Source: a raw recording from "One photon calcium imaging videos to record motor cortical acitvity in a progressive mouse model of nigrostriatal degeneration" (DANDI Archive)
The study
MitoPark mice, which gradually lose nigrostriatal dopamine neurons, and control mice are imaged repeatedly at several ages during a reach-to-grasp task, to ask how motor cortical activity and skilled movement relate to declining striatal dopamine.

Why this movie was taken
It is one of many sessions in the collection, not chosen for its content. It shows control mouse ncb1847 at the 16-week age point, freely moving; no reach times are given. Excitatory neurons of primary motor cortex (M1), listed as layer 5 intratelencephalic cells, express GCaMP6f (brighter when calcium rises as a neuron fires). They are seen from the side through a prism lens with a head-mounted one-photon microscope at 20 Hz. Left: fluorescence with out-of-focus glow, fixed contrast; any blood vessels look dark. Right: local dF/F of the same field minus its 25 px blur, which removes field-wide changes, zeroed at each pixel's 25th percentile, from -0.2% (black) to +3.0% (white); active neurons appear as bright spots, but vessel edges can show with motion or width changes. Excerpt of 59.45 s, 171 frames, each averaging 7 raw frames (about 0.35 s), so fast events are blurred. No motion or bleaching correction was applied here. Scale not recorded; orientation may be rotated or mirrored.

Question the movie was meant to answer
Which places in this control motor cortex field change in fluorescence during the session, when, and how are these changes distributed?

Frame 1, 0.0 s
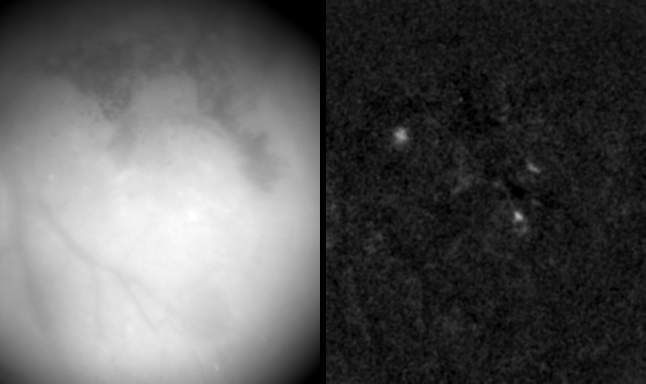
The motor cortex is nearly quiet as the excerpt opens, with only a few sites above their own low baseline. The cells being followed are excitatory M1 neurons, listed as layer 5 intratelencephalic cells, which in other work project to cortex and striatum on both sides of the brain [PMC6120881], where dopamine shapes corticostriatal transmission. When such a neuron fires, calcium enters through voltage-gated channels and GCaMP6f brightens, then dims over hundreds of milliseconds as calcium is cleared, so each spot reports a burst of spiking rather than single spikes. The study asks how this activity changes as dopamine declines; this control mouse should have an intact dopamine supply, and supplies the comparison.

The raw fluorescence is mostly diffuse, probably neuropil and out-of-focus cells, crossed by branching vessels where blood absorbs light. Irregular dark patches along one margin may be blood or surface vessels over the prism face. Against this, one compact, rounded spot lies apart from the others and is probably an active soma. Two smaller spots flank a dark dF/F patch; the brighter of these matches a bright point in the raw image and is probably a cell. The thin, curved one may be a process or a partly out-of-focus cell; the tissue sits at its usual position here, so displacement is an unlikely cause. Most of the field stays near baseline, so activity is sparse and scattered, with no reach known to accompany it.

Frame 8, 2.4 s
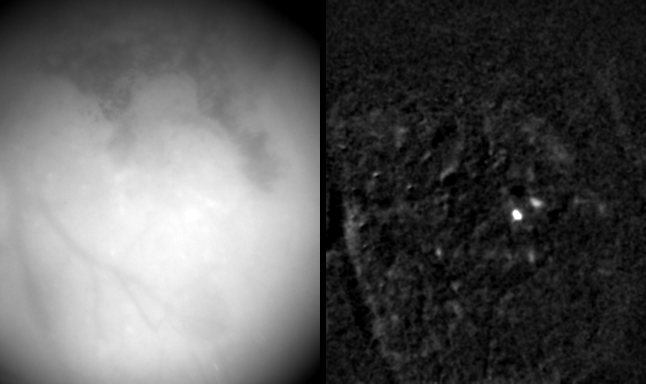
Activity passes from one set of M1 neurons to another, with neighbours rising at different times rather than together. The isolated, rounded cell dims gradually to about half over the first second and a half and is faint by 2.4 s, slower than calcium clearance alone, so its firing probably tapers. Meanwhile the cell beside the dark patch, already active at 0.0 s, climbs steadily to near the display ceiling by 1.0 s and stays bright to 2.4 s. Because GCaMP6f in other work decays within hundreds of milliseconds after brief firing, this plateau probably means repeated spiking, though saturated display contrast hides its exact course. A nearby cell rises from 1.0 s, peaks at about 1.8 s and then fades, while a closer neighbour appears at 2.1 s and strengthens. These compact, staggered signals suggest individual drive rather than one shared burst.

The tissue also shifts: vessel edges stand out at 0.7 s and, with bright and dark sides reversed, at 2.4 s, probably from head or body movement. Small specks appearing only then are not secure activity.

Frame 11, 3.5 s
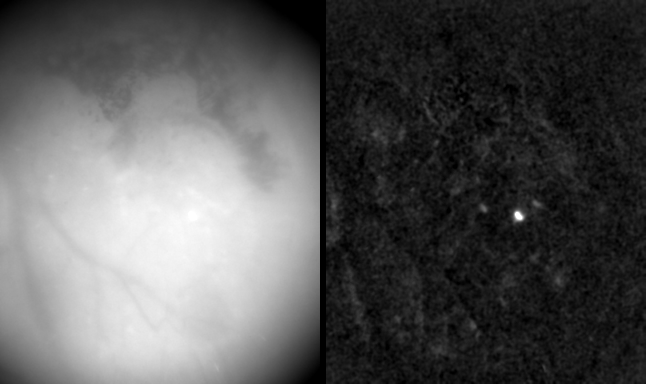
One M1 neuron keeps firing while its neighbours drop in and out around it. The cell beside the dark patch stays at the display ceiling through 3.5 s, now more than two seconds, which strengthens the case for repeated spiking, since GCaMP6f should have decayed after a single burst. Its close neighbour instead fades steadily from 2.8 s and is faint by 3.5 s, as expected when firing slows and calcium is cleared. A weak spot on the opposite side appears at 3.1 s and persists, probably another cell starting to fire, and a more distant one rises at 2.8 s and is fading by 3.5 s. Even nearby cells therefore follow separate time courses.

Vessel edges vanish between 2.8 and 3.1 s as the tissue settles, yet these compact signals remain, so motion does not explain them. The dark patch outlasts the shift and fills in only by 3.5 s, so it may be a usually active cell that had paused. A broad glow peaking at 3.1 s is probably neuropil or out-of-focus cells.

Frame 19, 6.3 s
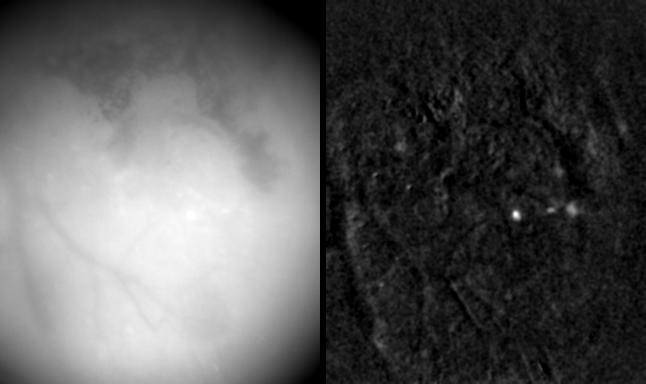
One M1 neuron keeps firing while brief activity recruits other cells elsewhere. The persistent cell remains bright to 6.3 s, having been active since the excerpt opened, so repeated spiking, with calcium entry outpacing clearance, is the likely explanation. Its signal begins to fall slightly from about 5.6 s and looks smaller by 6.3 s, perhaps as firing eases. A fainter shoulder beside it, clearest at 4.9 s and fading afterward, may be an overlapping neighbour or a process of the same cell. The weak cell on its opposite side fades by 4.5 s, ending a short episode.

Farther away, a diffuse glow at 4.5 s narrows by 4.9 s and dims as a compact neighbour rises at 5.2 s. That neighbour is still active at 5.9 s and fading at 6.3 s, suggesting out-of-focus cells or neuropil followed by a separate neuron.

At 6.3 s a rounded signal appears near the dark margin and is probably another neuron starting to fire. Vessel edges return in the same frame, however, so the tissue has shifted and the thin spot beside it is less secure.

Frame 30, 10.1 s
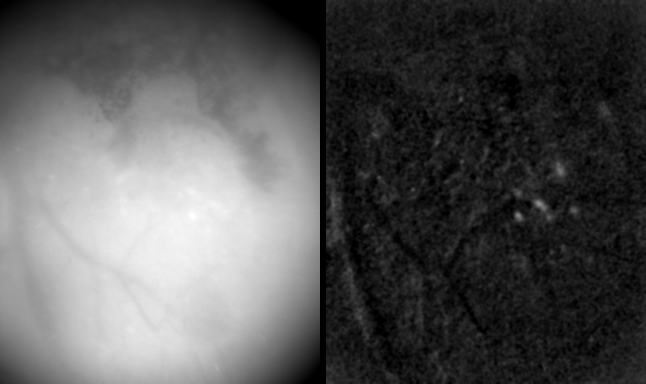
The long-active M1 neuron is finally winding down while activity passes to its neighbours. It has dimmed in steps since about 6 s, still holds more than half its peak at 9.4 s and is clearly dimmer at 10.1 s, so firing probably slowed enough for calcium clearance to overtake entry after more than nine seconds. The cell near the dark margin strengthens at 7.0 s, when vessel edges are faint, which supports the earlier reading of a neuron starting to fire; it peaks at 7.3 s and fades by 8.4–8.7 s. Another cell flashes at 6.6–7.0 s and is nearly gone at 7.7 s, a much shorter episode.

Beside the long-active cell, a neighbour rises at 8.7 s and peaks near 9.4 s. By 10.1 s its signal is elongated, perhaps two adjoining cells, and a separate cell toward the dark margin has appeared. These overlapping but offset episodes could reflect shared local input or chance.

Vessel edges strengthen at 8.4–9.4 s, so tissue shift makes the diffuse glow on the opposite side insecure, although a weaker patch was already there at 7.0 s.

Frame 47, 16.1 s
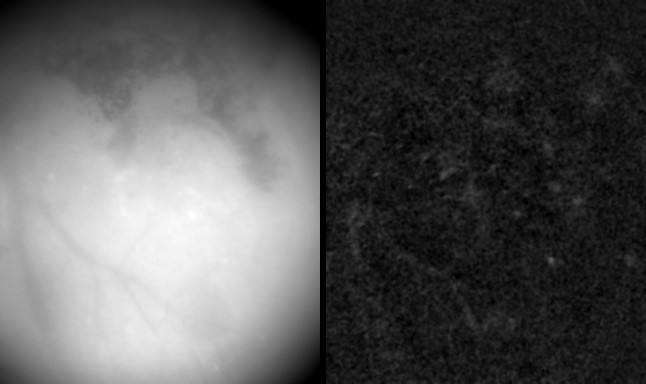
The local group of M1 neurons passes through one more strong episode and then falls nearly quiet. The neuron on the far side of the group, near the dark margin, which already fired at about 7 s, is faint at 10.1 s but reaches the display ceiling by 10.8 s, bright enough to stand out in raw fluorescence, so it probably fired a second strong burst. It is still bright at 12.2 s and weak by 13.3 s, suggesting that spiking continued before calcium clearance won.

The long-active cell does not resume. Instead a separate neuron about one soma width from it rises at 11.5 s, peaks at 11.9 s and fades by 13.3 s. It lies where the shoulder appeared at 4.9 s, so that shoulder was probably this overlapping neighbour. Vessel edges are strong at 12.2 s, but the shift is far smaller than the distance between the two cells; the broad glows elsewhere are less secure. By 13.3 s, with the tissue settled, another neighbour is active; it peaks at 14.3 s and fades by 16.1 s. Only faint sites remain then, including a small one farther from the dark margin. Neighbouring cells thus peak in turn, perhaps through shared local input or by chance, and nothing here shows one driving another.

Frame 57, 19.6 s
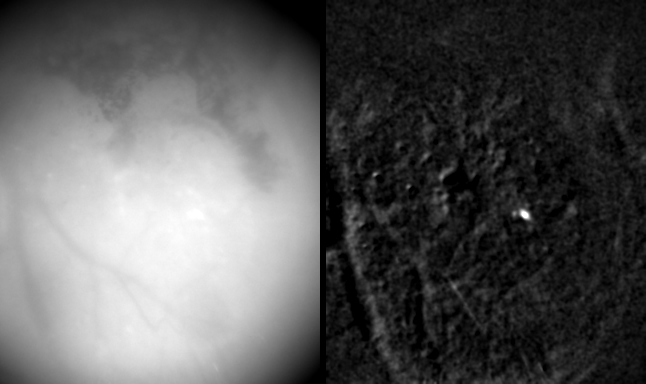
A single M1 neuron breaks the quiet spell with a strong, localized episode. Until 17.8 s the local group shows only faint sites, including the small one farther from the dark margin, which dims away. Between 17.8 and 18.5 s one cell rises sharply, then stays near the display ceiling through 19.6 s and brightens its spot in raw fluorescence. It is the same neuron that fired at 11.9 s beside the long-active cell, which itself stays silent, so the two close neighbours are recruited separately. A signal held for over a second fits a sustained train of spikes, with calcium entry keeping pace with clearance. The far-side neuron shows only a weak signal at 18.5 s that dims by 19.6 s, so any shared drive was brief or uneven.

The tissue shifts strongly at 19.6 s, pairing bright and dark edges along vessels, so the many new specks and the faint shoulder on the active cell are insecure. The active cell was already bright before this shift. A dark patch beside a curved bright edge also appears now, well away from the one at the start of the excerpt, and is probably displacement.

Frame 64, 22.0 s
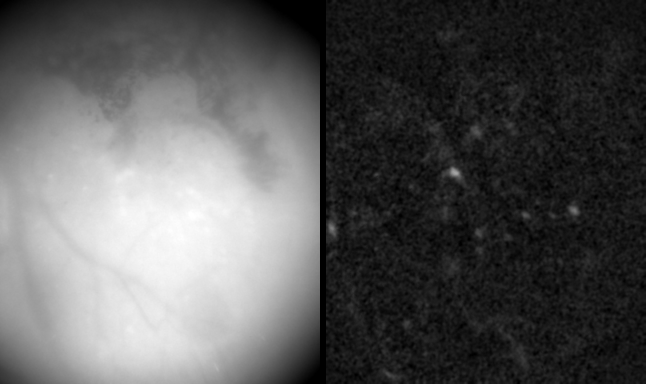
The M1 population moves from one strongly active neuron to weaker firing spread over several cells. The cell that dominated at 19.6 s is still bright at 19.9 s, shrinks by 20.3 s and is faint by 22.0 s. This decay over roughly a second or more probably reflects firing that tapers while calcium is cleared, as GCaMP6f would fall faster after an abrupt stop.

By 21.0 s, with the tissue fairly still, modest signals mark several sites on both sides of it. One peaks near 21.3 s as a close neighbour is quiet; the neighbour reappears as it fades, so adjacent cells again take turns. A cell farther along is clear at 21.0 s and again at 22.0 s.

The dark patch goes as the tissue settles, supporting displacement. The curved signal beside it, however, survives at 21.0 s and becomes a compact spot by 22.0 s, so a neuron is probably firing there, its shape distorted by the renewed shift at 21.3–21.7 s.

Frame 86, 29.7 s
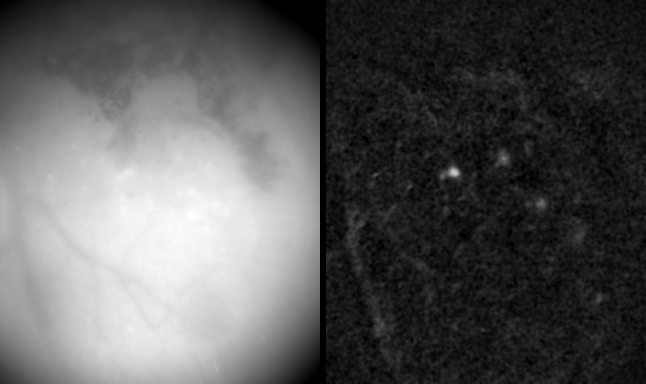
The M1 population keeps activity sparse but passes it between two clusters of cells. The neuron on the far side of the group, which fired at 7 and 11 s, is strongly active from 22.4 s, peaks again at 23.4 s, bright enough to show in raw fluorescence, and is weak by 25.9 s, fitting repeated bursts followed by calcium clearance. Several weak cells in both clusters are then active, including a broader, softer signal, probably a slightly out-of-focus soma, that has faded by 28.3 s.

At 27.3 s a site just beside the earlier peak brightens. Its small offset, with other cells in place, suggests a close neighbour rather than the same cell firing again. It fades by 29.7 s, whereas a nearby cell stays active from 27.3 s. Between the two clusters, one cell rises by 28.3 s and is still visible at 29.7 s, while another close to it flashes only at 28.7–29.0 s, so neighbours again differ in duration.

The neuron that became compact at 22.0 s dims through 25.9 s, then climbs again from 28.7 s and is strong at 29.7 s. Its reappearance at the same place supports a real, repeatedly recruited cell, though the long vessel edge signals tissue shift or width change at 29.7 s, leaving its shoulder insecure.

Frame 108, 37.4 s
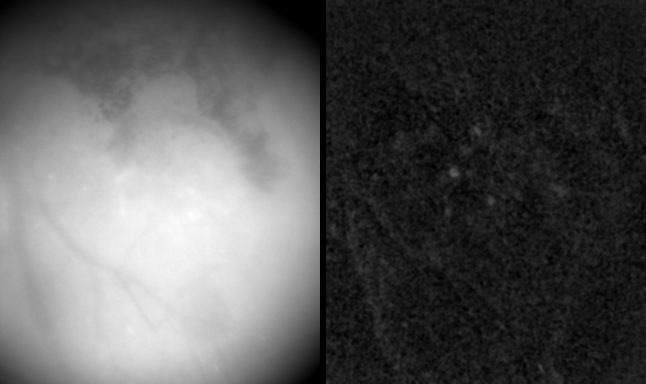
One M1 neuron fires strongly, a scattered set of others joins as it weakens, and the field then falls nearly quiet. The recurring cell from 29.7 s reaches the display ceiling by 31.1 s, with the tissue nearly still, and stays bright at 32.2 s, probably from sustained spiking. It is weaker from 33.6 s and faint by 37.4 s, so calcium clearance has probably overtaken entry.

The neuron that dominated at 18.5–19.9 s is faint at 32.2 s, near the ceiling by 33.2 s and gone by 36.0 s. Three more sites are active at 33.6 s: one soft and close to the recurring cell, one far from it and strongest at 33.2 s, and the isolated cell from the start of the excerpt, which peaks again at 34.3 s. Tissue shifts then, but all three remain, dimmer, after it settles at 35.0 s, so they are probably real cells. Their overlap could reflect shared input, though no behaviour is available to test this.

The recurring cell's shoulder disappears at 31.1 s and is distorted in the shifted frames, suggesting displacement contributes. A close neighbour on its other side appears at 35.7 s, peaks at 36.0 s and fades smoothly until about 37 s. The tissue shifts only in the middle of that course, so this is probably a brief burst in another neuron.

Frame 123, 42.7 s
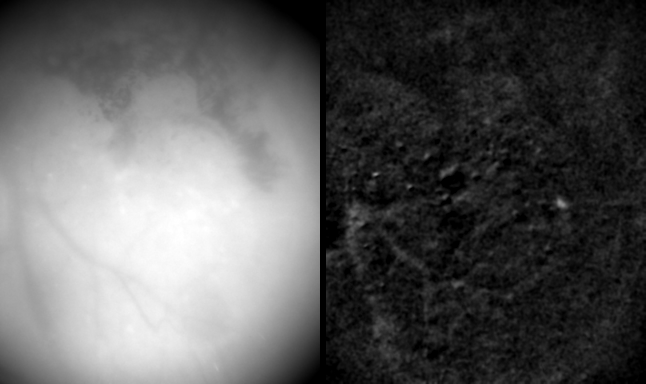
The M1 population stays at low, scattered firing, with weak cells replacing one another, before one neuron on the side away from the main vessels becomes clearly active. The brightest remaining cell at 37.4 s is still visible at 38.5 s, but appears smeared at 39.2 s and then fades, as expected if firing slows and calcium is cleared. Another cell is faintly active from 39.9 to 42.0 s, while its neighbour is evident at 40.9 s and becomes the clearer of the two by 42.0 s. Their overlapping signals could reflect shared input or chance.

Far from this pair, a cell that was active at 14.3 s fires briefly again at 37.8–38.5 s and is gone by 39.2 s. At 42.0 s a compact signal appears a few cell widths from that site, so it is another neuron; it peaks at 42.3 s and remains at 42.7 s. It was bright before the strong tissue shift at 42.7 s, so motion does not explain its appearance, whereas the new paired specks and vessel edges are insecure. The shift also hides whether the central pair is still firing.

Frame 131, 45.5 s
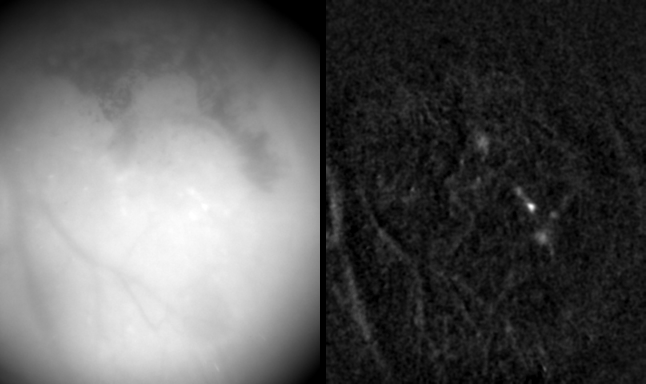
The M1 population falls nearly quiet, then several neurons switch on close together. The cell active at 42.7 s weakens at 43.0 s and is almost gone by 44.4 s, as expected when firing stops and calcium is cleared. A second cell shows briefly at 43.0 s, fades to a faint spot by 44.4 s, then rises at 44.8 s, is strongly bright at 45.1 s and stays so at 45.5 s, also standing out in raw fluorescence. The same neuron probably fired weakly, paused, then burst.

A fainter extension from it may be a process or an adjoining cell. Toward the dark margin, a softer signal, probably an out-of-focus soma, also appears at 44.8 s and narrows by 45.5 s, and a neighbour on the opposite side rises in the same frame and is stronger at 45.5 s. All three switch on within one averaged frame, about 0.35 s, with little change in tissue position between 44.4 and 44.8 s. This near-synchrony, unlike the earlier turn-taking, could reflect shared input.

The tissue is displaced differently by 45.5 s, when vessel edges are strong, yet all three signals persist, so motion alone does not explain them. The dark central patch vanishes with that change, again favouring displacement.

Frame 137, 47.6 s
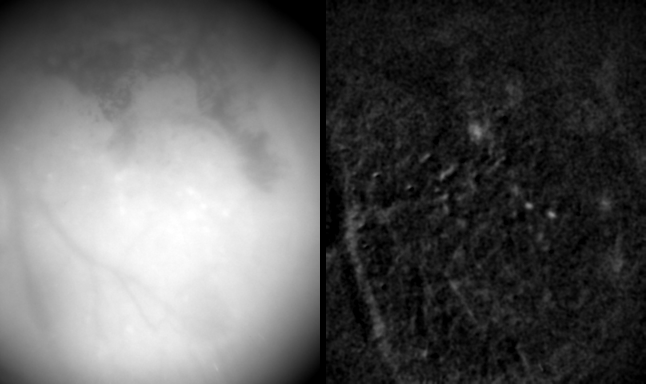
The M1 group that switched on together now separates, its members fading at different rates while a neighbour takes over. The brightest cell at 45.5 s declines steadily through 47.6 s, consistent with tapering firing as calcium is cleared. Its neighbour on the side away from the dark margin peaks at 45.8 s and is nearly gone by 47.2 s. A third cell beside them, only faint at 45.5 s, rises sharply by 46.2 s and stays bright to 47.2 s, when the tissue is fairly still, so it probably fired repeatedly. The earlier extension ends in its own persistent spot, favouring an adjoining cell, though a process remains possible.

Activity also spreads outward: a broad glow, probably neuropil or out-of-focus cells, appears at 46.5 s and persists to 47.2 s, while two weak sites farther from the main vessels become clear by 47.2 s.

Strong tissue shift at 47.6 s makes the new specks, the glow's loss and the brightening near the dark margin insecure.

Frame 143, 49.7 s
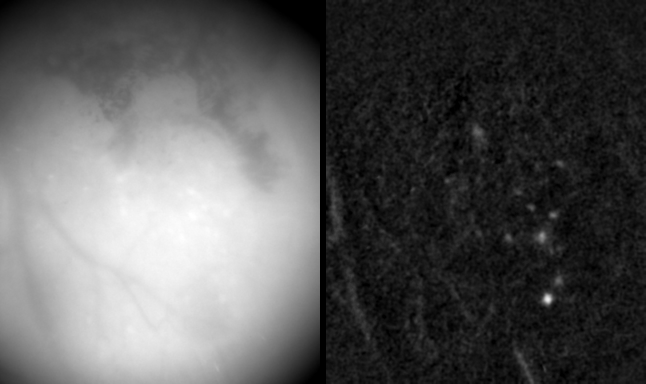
Activity in M1 moves from the fading group to cells farther from the dark margin, led by one strongly firing neuron. That neuron appears at 47.9 s, brightens quickly by 48.6 s and stays bright to 49.7 s, probably from sustained spiking in which calcium entry keeps pace with clearance. It is the distant cell that fired at 33.2 s, now recruited again. A member of the fading group, the neighbour that peaked at 45.8 s, also fires again: it rises at 48.6 s, peaks near 49.0 s and remains active, joined by a weaker cell at 49.0 s. A close neighbour of the lead neuron emerges at 49.3 s and remains clear at 49.7 s. This staggered recruitment could reflect shared local input, though nothing shows the lead neuron driving the others. Another cell, nearer the dark margin, is clear at 49.0 s and fading by 49.7 s.

As the tissue settles at 49.7 s, the specks and most vessel edges vanish, but these signals remain. The soft signal near the dark margin also survives, dimmer, so it was probably partly a real out-of-focus cell, exaggerated by the shift. One short vessel stretch at the edge of the field has meanwhile brightened along its centre, which may mean that it holds less light-absorbing blood.

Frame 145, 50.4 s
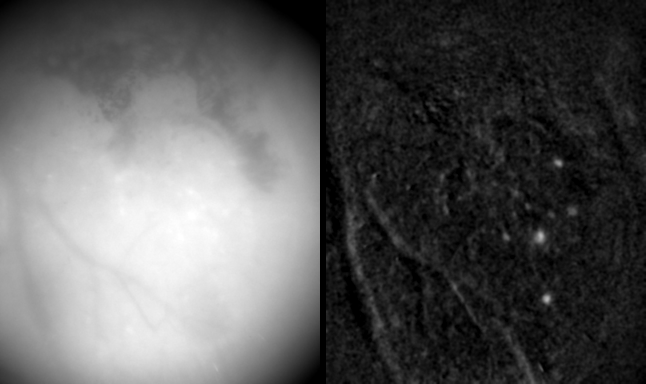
Firing in the M1 group shifts back from the lead neuron toward cells nearer the dark margin. The lead neuron remains bright but dims through 50.4 s, so its spiking is probably tapering as calcium is cleared. Its close neighbour, clear until 49.7 s, is weak by 50.0 s and nearly gone by 50.4 s, a much briefer episode. The second cell instead brightens at 50.0 s and stays bright, probably from renewed or faster spiking, while the weaker cell beside it peaks at 50.0 s and then fades.

Nearer the dark margin, the cell that was clear at 49.0 s and faint at 49.7 s rises again by 50.0 s and holds, probably a second burst. A weak signal at 50.4 s lies at the far-side neuron that fired at 11 and 23 s; the separate, fading cell beside it is still faintly visible, so displacement of that cell does not explain it.

Most vessel edges that brighten along one side by 50.4 s do so as the tissue shifts. The short vessel stretch at the field edge differs: it was already bright along its centre at 49.7 s and stays so, so less blood in it, perhaps through narrowing, is a likelier cause there. The soft signal near the dark margin was already weaker at 50.0 s, but its disappearance during this shift is insecure.

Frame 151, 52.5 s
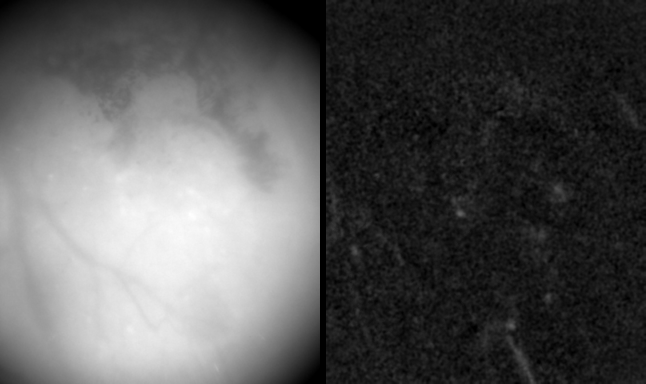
The M1 group winds down together, leaving weak activity in a few scattered cells. The lead neuron and the second cell both dim progressively from 50.7 s and are faint by 52.5 s. A decline lasting over a second probably means their firing tapers as calcium is cleared, since GCaMP6f would fall faster after an abrupt stop. The cell nearer the dark margin, which had been holding, is already much weaker at 50.7 s and is lost by 51.1 s, so its episode ends sooner.

As these fade, a soft signal near that cell's site is visible at 51.4 s and gone by 52.1 s, while another, slightly farther from the margin, is clear from 51.8 s and persists, probably a slightly out-of-focus soma.

Tissue shift peaks at 50.7 s and largely settles by 51.1 s, so motion does not explain the continued decline. The vessel stretch at the field edge stays bright in the settled tissue too, which rules out sideways displacement as its main cause. At 52.5 s a compact spot appears toward the main vessels and is probably a neuron starting to fire; another, at the end of that bright vessel stretch, is less secure.

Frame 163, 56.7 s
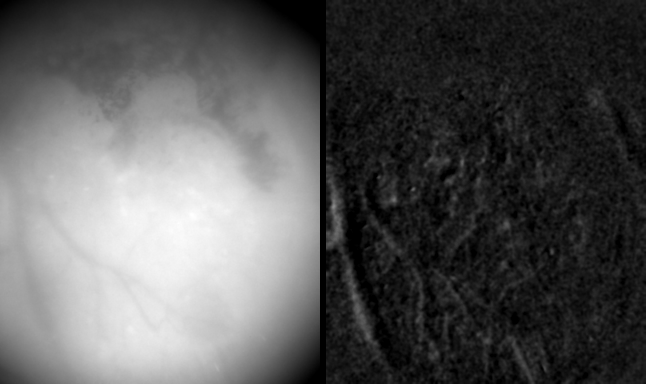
The M1 population nears silence, then a small set of neurons fires in brief, staggered episodes. The soft cell noted as persisting is lost by 53.2 s. The spot toward the main vessels holds through 52.8 s with the tissue still, dims and smears at 53.2 s and is gone by 53.9 s, so it was probably a short, weak episode. One compact cell appears at 53.9 s and remains until 56.0 s, probably through repeated spiking; it sits where the strongest cell fired at 45.1 s. Two others join it at 54.6 s; one is gone by 55.3 s, while the other peaks at 54.9 s and persists. The lead neuron of the earlier group fires again at 54.9 s, is the brightest through 55.6 s and weakens by 56.0 s as another site rises. Several of these are therefore cells recruited before, and their staggering could reflect local input or chance.

The tissue is fairly still at 54.9–55.3 s, so those spots are secure. By 56.7 s, strong paired vessel edges show displacement, which may hide weak firing; the new specks are insecure, as are the soft patches along the dark margin.

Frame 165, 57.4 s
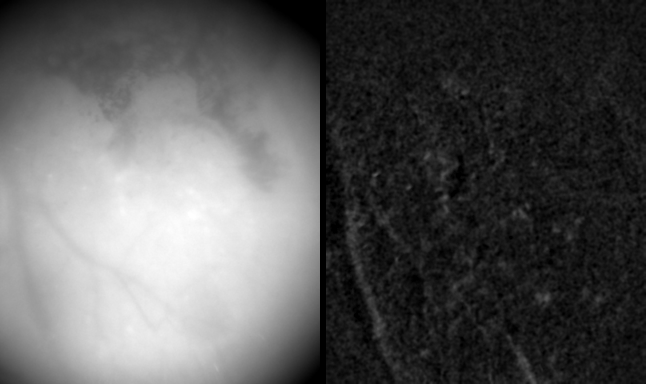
The M1 population stays at low, scattered firing, with two neurons showing only a brief signal before weak activity lies mainly in cells away from the main vessels. As the paired vessel edges subside at 57.0 s, two compact, neighbouring somata stand out in the middle of the field; both are lost by 57.4 s. Their loss within one frame fits brief firing followed by rapid calcium clearance, but displacement at 56.7 s could have hidden an earlier start, and renewed distortion at 57.4 s could blur a weak remainder.

On the side away from the main vessels, an elongated signal persists but weakens, while a fainter site nearby broadens. Farther from the dark margin, a soft signal returns at 57.4 s at the site of the lead neuron that fired at 54.9–55.6 s, so that cell is probably firing weakly again, though one frame cannot secure it. The central dark patch and its bright border change shape with the tissue, again favouring displacement over paused firing.

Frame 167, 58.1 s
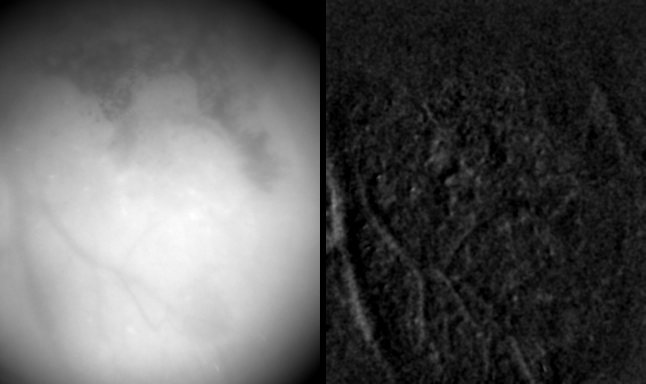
The M1 population falls back toward silence, with one brief, weak episode outlasting the others. The soft signal at the lead neuron's site is still in place at 57.7 s, with its fainter neighbour. This second frame supports the reading of that cell firing weakly again. The elongated signal and the fainter site near it, both nearer the dark margin, have instead largely faded by 57.7 s, before the strongest tissue shift, so their firing probably stopped and calcium was cleared.

By 58.1 s the soft signal and its neighbour are no longer distinct. Bright and dark edges now run along the main vessels and their fine branches, so the tissue has moved, perhaps with some vessel width change. A real end to firing is plausible, but displacement could hide so weak a signal. The patches around the central dark area change shape with this shift and are not secure activity.

